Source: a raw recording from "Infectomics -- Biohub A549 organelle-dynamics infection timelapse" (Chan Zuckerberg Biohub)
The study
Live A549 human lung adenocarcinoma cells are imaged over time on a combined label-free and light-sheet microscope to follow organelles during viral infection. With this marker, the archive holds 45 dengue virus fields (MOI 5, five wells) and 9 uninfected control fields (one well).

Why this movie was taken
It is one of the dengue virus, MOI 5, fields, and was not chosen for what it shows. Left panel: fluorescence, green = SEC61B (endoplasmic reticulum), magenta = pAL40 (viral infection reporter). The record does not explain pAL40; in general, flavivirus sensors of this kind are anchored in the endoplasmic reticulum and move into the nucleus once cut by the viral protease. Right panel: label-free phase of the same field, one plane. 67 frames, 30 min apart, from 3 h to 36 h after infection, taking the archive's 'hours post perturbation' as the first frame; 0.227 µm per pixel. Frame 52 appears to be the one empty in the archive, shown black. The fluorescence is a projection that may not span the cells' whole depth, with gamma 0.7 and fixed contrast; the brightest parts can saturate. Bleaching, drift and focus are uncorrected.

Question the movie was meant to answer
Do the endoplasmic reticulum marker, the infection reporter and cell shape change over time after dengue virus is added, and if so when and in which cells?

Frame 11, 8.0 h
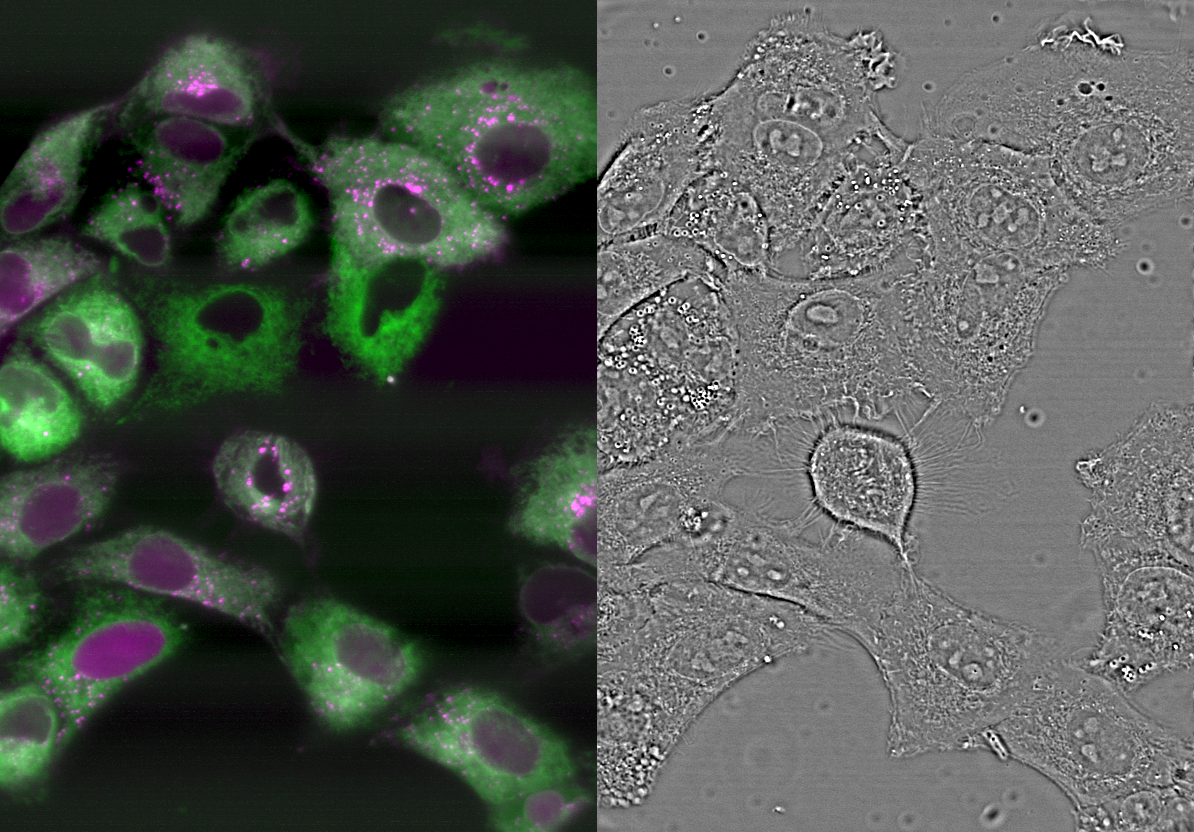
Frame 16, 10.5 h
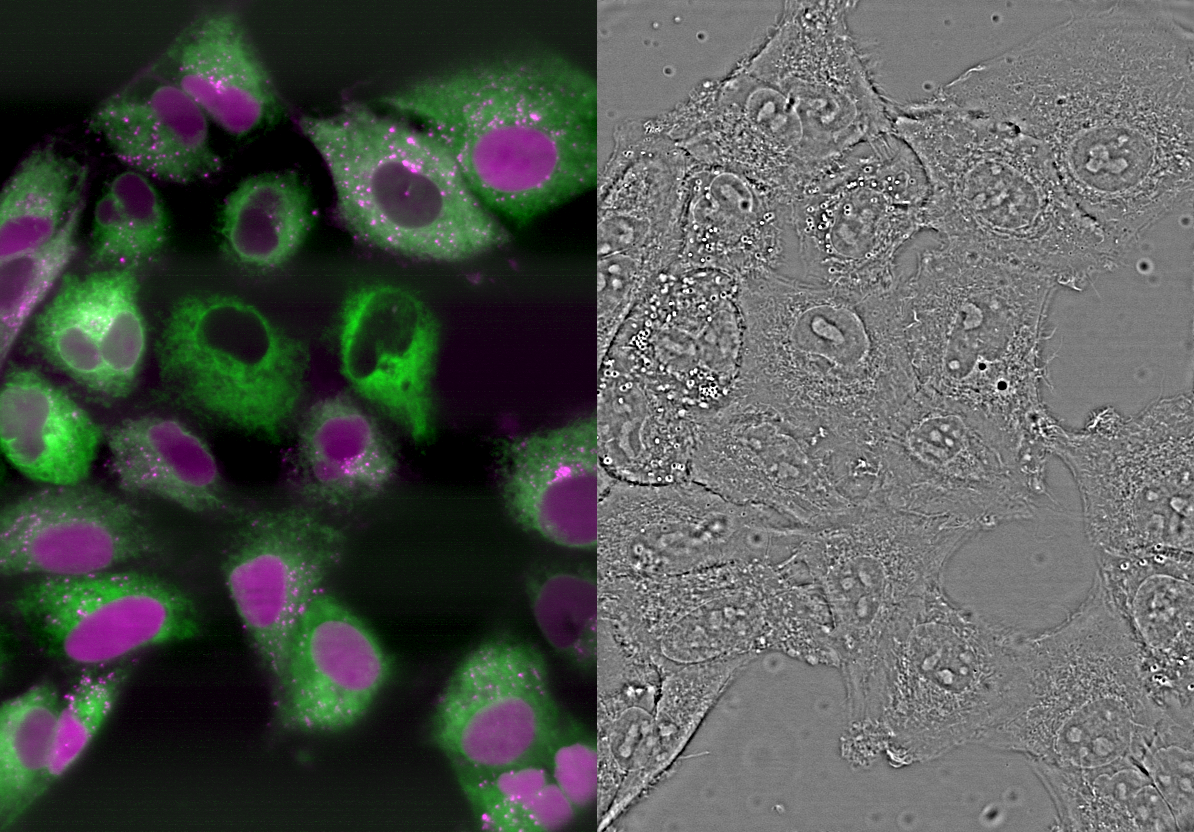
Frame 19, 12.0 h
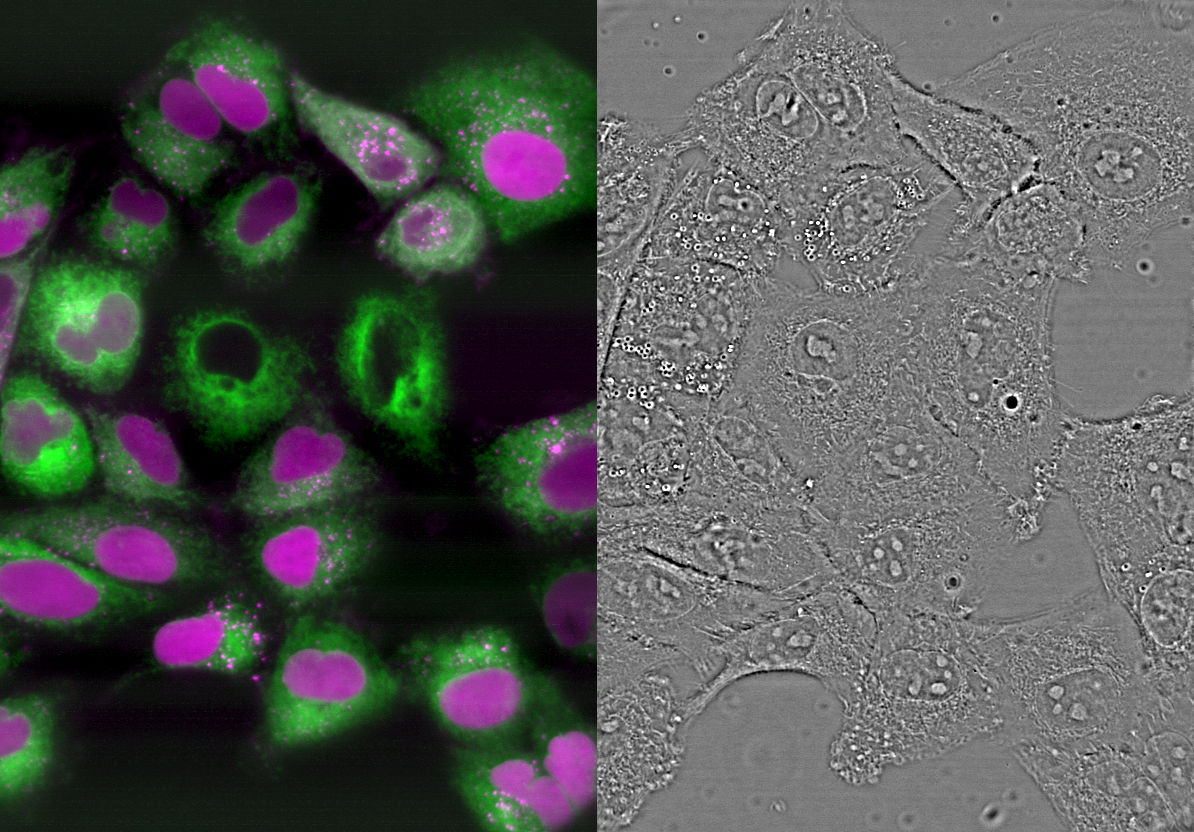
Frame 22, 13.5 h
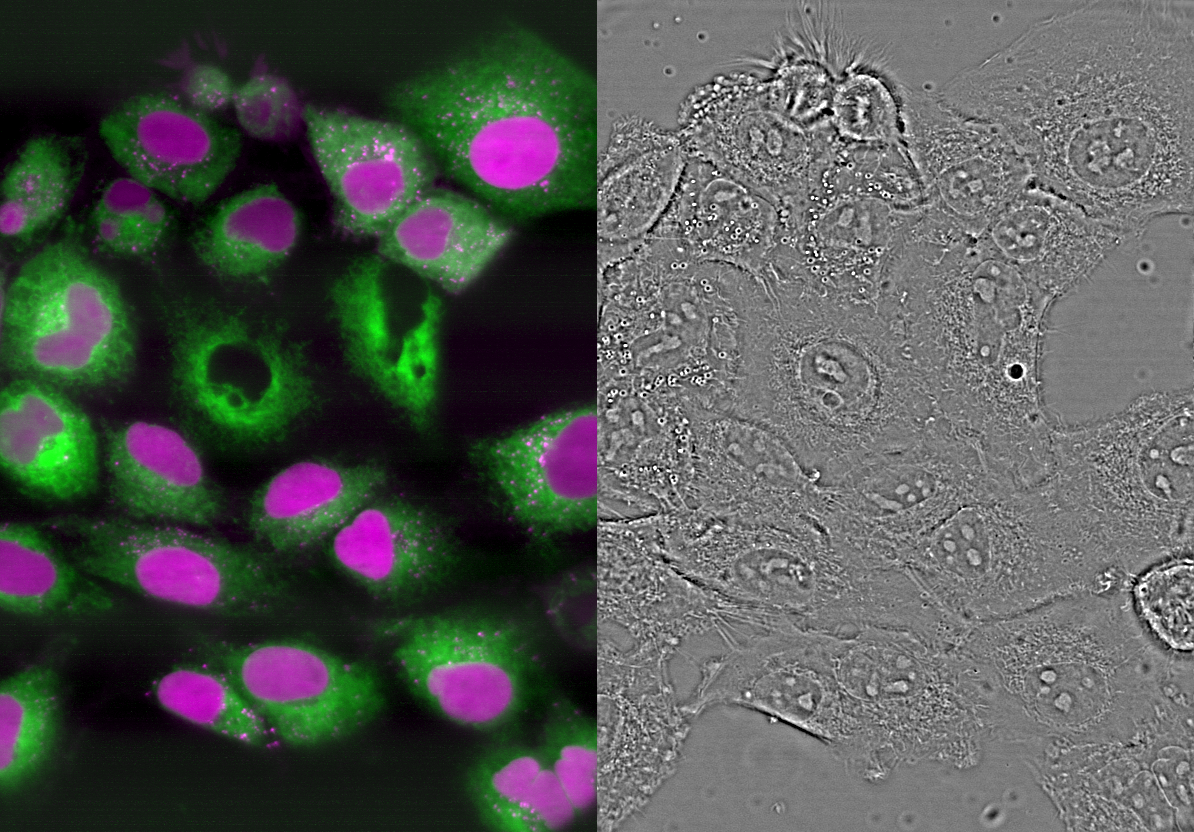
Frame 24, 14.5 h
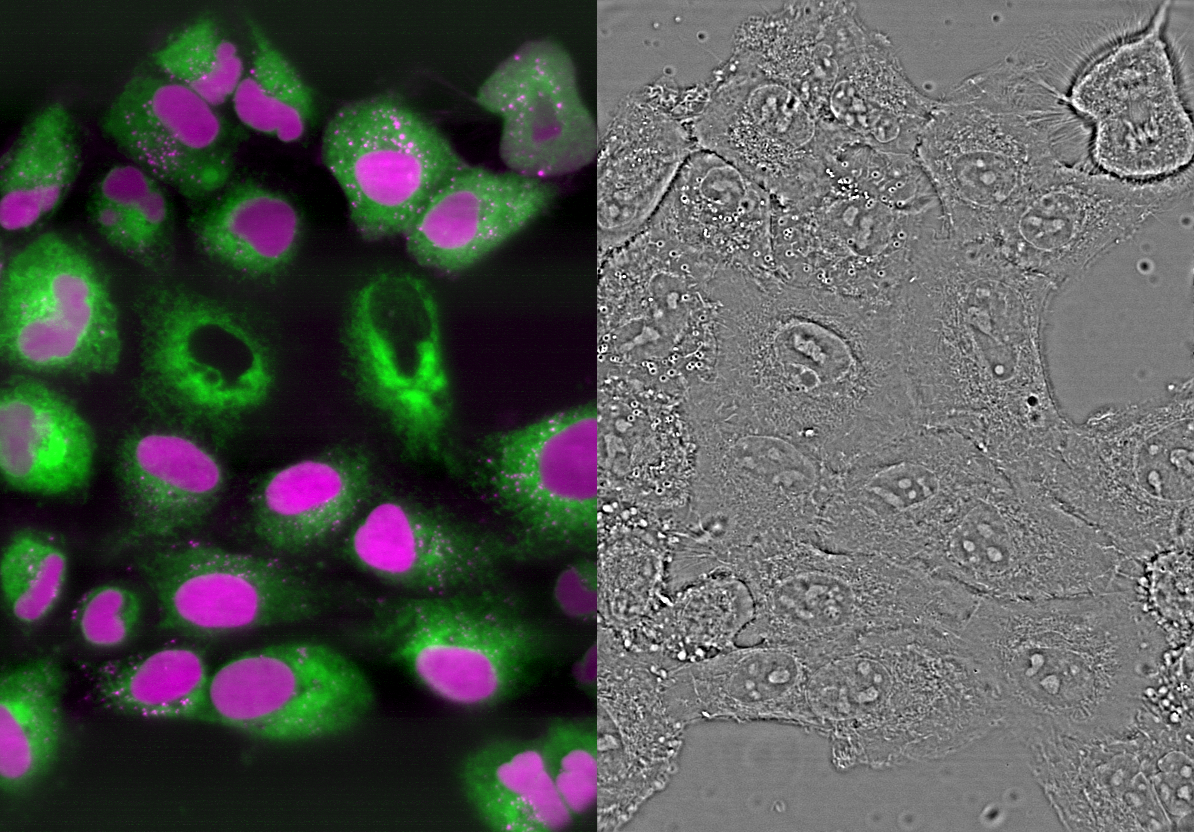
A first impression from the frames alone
Nuclear reporter switch follows mitosis in the slow cells. Seen: the cell below the reporter-poor pair has a dark nucleus at 7.5 h, is mitotic at 8.0 h, and its daughters fill from 8.5 to 10.5 h. The dark-nucleus cell is unswitched at 11.0 h, divides by 12.0 h, and its daughters exceed their cytoplasm by 13.0-13.5 h. Established: dengue RNA is translated at the ER, and mitosis reorganises ER and opens the envelope. Inference: division may expose anchored reporter to protease, bring separate ER pools together, or let cut product reach chromatin and stay there. The switch would then depend partly on cell-cycle time rather than viral load alone. Several cells switch without dividing, so mitosis is not required, and coincidence during field-wide switching is the main alternative.

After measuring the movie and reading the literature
No general link between division and dengue reporter
Two dengue-exposed cells fill their nuclei with the infection reporter after dividing, but both had begun filling beforehand, and across 15 divisions the filling came anywhere from half an hour to ten hours later, or not at all, so the match is most likely coincidence, although a modest effect cannot be excluded.

Two things come first. The decisive experiment, stopping cells before mitosis, is not in this dataset. And one of the two cells in the finding did fill unusually fast after dividing. What follows concerns timing, not cause.

The reporter is expected to sit on the endoplasmic reticulum until viral protease frees it to enter the nucleus (general knowledge; the record does not describe pAL40). The first reader saw two late cells fill after division and proposed that mitosis helps flip the switch.

Both divisions are there, but neither mother was simply dark. The first climbed from a nuclear-to-cytoplasmic ratio of 0.4 at 3 h to 0.9 at 7.5 h, before rounding; its daughters then stayed at 0.7-0.9 and crossed 1.3 only 2-2.5 h after division. The second rose from about 0.4 to 0.7 before metaphase at 11.5 h, was at 1.1-1.5 half an hour later, and reached 6. Against undivided cells at the same starting ratio, the first gained less than 93-95% of comparison windows and the second more than 84-93%. The two examples point opposite ways.

Across three infected wells, 26 of 28 daughters from 15 divisions switched, 0.5-9.75 h after division, median 3.6 h; 7 of 26 did so within 2 h. In all four families with such a fast switch the mother was already rising. The other two daughters still looked dark 24 h after division; they may be uninfected, so they show only that division is not sufficient. All 16 tracked undivided cells switched, so it is not necessary. With clock time stratified, switch hazard in the 2 h after mitosis was 0.97 times that in other cell-frames, with a wide interval of 0.19-2.3. Gain across mitosis exceeded that of undivided cells in 4 of 8 families, mean excess zero. In an uninfected field, daughters of three divisions stayed dark.

Projection could distort the first frames after division, when cells are round and thick, and may contribute to the second cell's early step; it cannot produce the sustained rise.

One effect of mitosis was seen in the cell measured for it: an already switched nucleus fell from 9.1 to 1.3 on entering mitosis, and its daughters were at 4.7-7.7 within 1 h, as expected for a nuclear-localised protein.

The best reading is coincidence between ordinary divisions and gradual, variable cleavage, as a similar published sensor shows in dengue-infected U2OS cells (PMC9640912). A modest acceleration in some cells, up to about two-fold, is not excluded: tracks were hand-selected and few. No general trigger is supported.

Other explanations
1. Mitosis triggers or gates the switch in general (about 4%). For: cell B. Against: 19 of 26 daughters lag over 2 h; mean excess 0.00, 4 of 8 families.
2. Mitosis speeds a switch already under way in some cells, by mixing ER pools or opening the envelope (about 16%). For: B (only 7-16% of undivided windows as fast), intervals allowing about a two-fold hazard. Against: A stalls, slower than 93-95% of windows; d6 and e4 gain no more than undivided cells. The mechanism is untested; it needs mitotic arrest or a protease inhibitor, absent here.
3. Mitosis briefly empties nuclei that had already switched: seen in the one cell measured. The large upper-right cell goes from N/C 9.1 (frame 22) to 1.3 (frame 23) and its daughters are at 4.7 and 7.7 by frame 25. Expected when an envelope opens around a nuclear-localised protein (established knowledge).
4. Imaging geometry: rounded, thicker cells in a projection raise raw signal and mix cytoplasm into the nuclear disc, so the first one or two frames after division are the least reliable, and B's early step could be partly this. It cannot explain B's later rise to 6.
5. Bleaching, drift, saturation, blank frame 52: ratios within one frame, gamma undone; frame 52 is far outside the window. Bleaching cannot raise N/C in some cells only.

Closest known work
Nearest opened: PMC9640912 (passages read). FlavER, an ER-anchored NLS reporter cut by NS2B3, live DENV-infected U2OS. Same: gradual nuclear rise from about 8 h, half-maximum near 14 h, none in mock (text to Figure 7). Differs: another cell line and construct; the passages read do not align traces to mitosis. Left as new: only a weak, mostly null alignment of such a reporter to mitosis; no positive finding.
Not opened, abstracts only: PMC5697845, NS4B-NS5 sensor releasing Cre to the nucleus, no mitosis in the abstract. PMC5676043, HSV-1 single-cell imaging linking cell-cycle-related proteins to successful viral gene expression; different virus, cell-cycle state rather than division. PMC7354628, NS2B3 cleaves nucleoporins; relevant to import, not mitosis.

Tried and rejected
Automatic segmentation and tracking placed nuclei off-centre and inflated N/C in dark cells; replaced by hand-placed nuclei snapped to the green hole. A check timed out. My earlier reading that cell B has no break in slope and resembles undivided neighbours was too strong; a check shows B is unusually fast.
Not run: hazard just before against just after mitosis, because tracks were chosen for dividing before the switch, and mothers that switched first were not counted; all 45 fields; arrested cells. Limits: legible cells only, sisters and overlapping comparison windows not independent, 8 families with a traced mother, cytoplasm ring can include neighbours, one transient in B2 d7 and an early bad value in U29 set aside. Slopes at N/C 1.0-1.5 were noisy: 0.096±0.123 within 2 h of mitosis, 0.152±0.040 at 2-5 h, 0.255±0.026 undivided; at 0.7-1.0, 0.152±0.047 within 2 h and 0.125±0.041 undivided. Literature searches in checks gave no direct match.

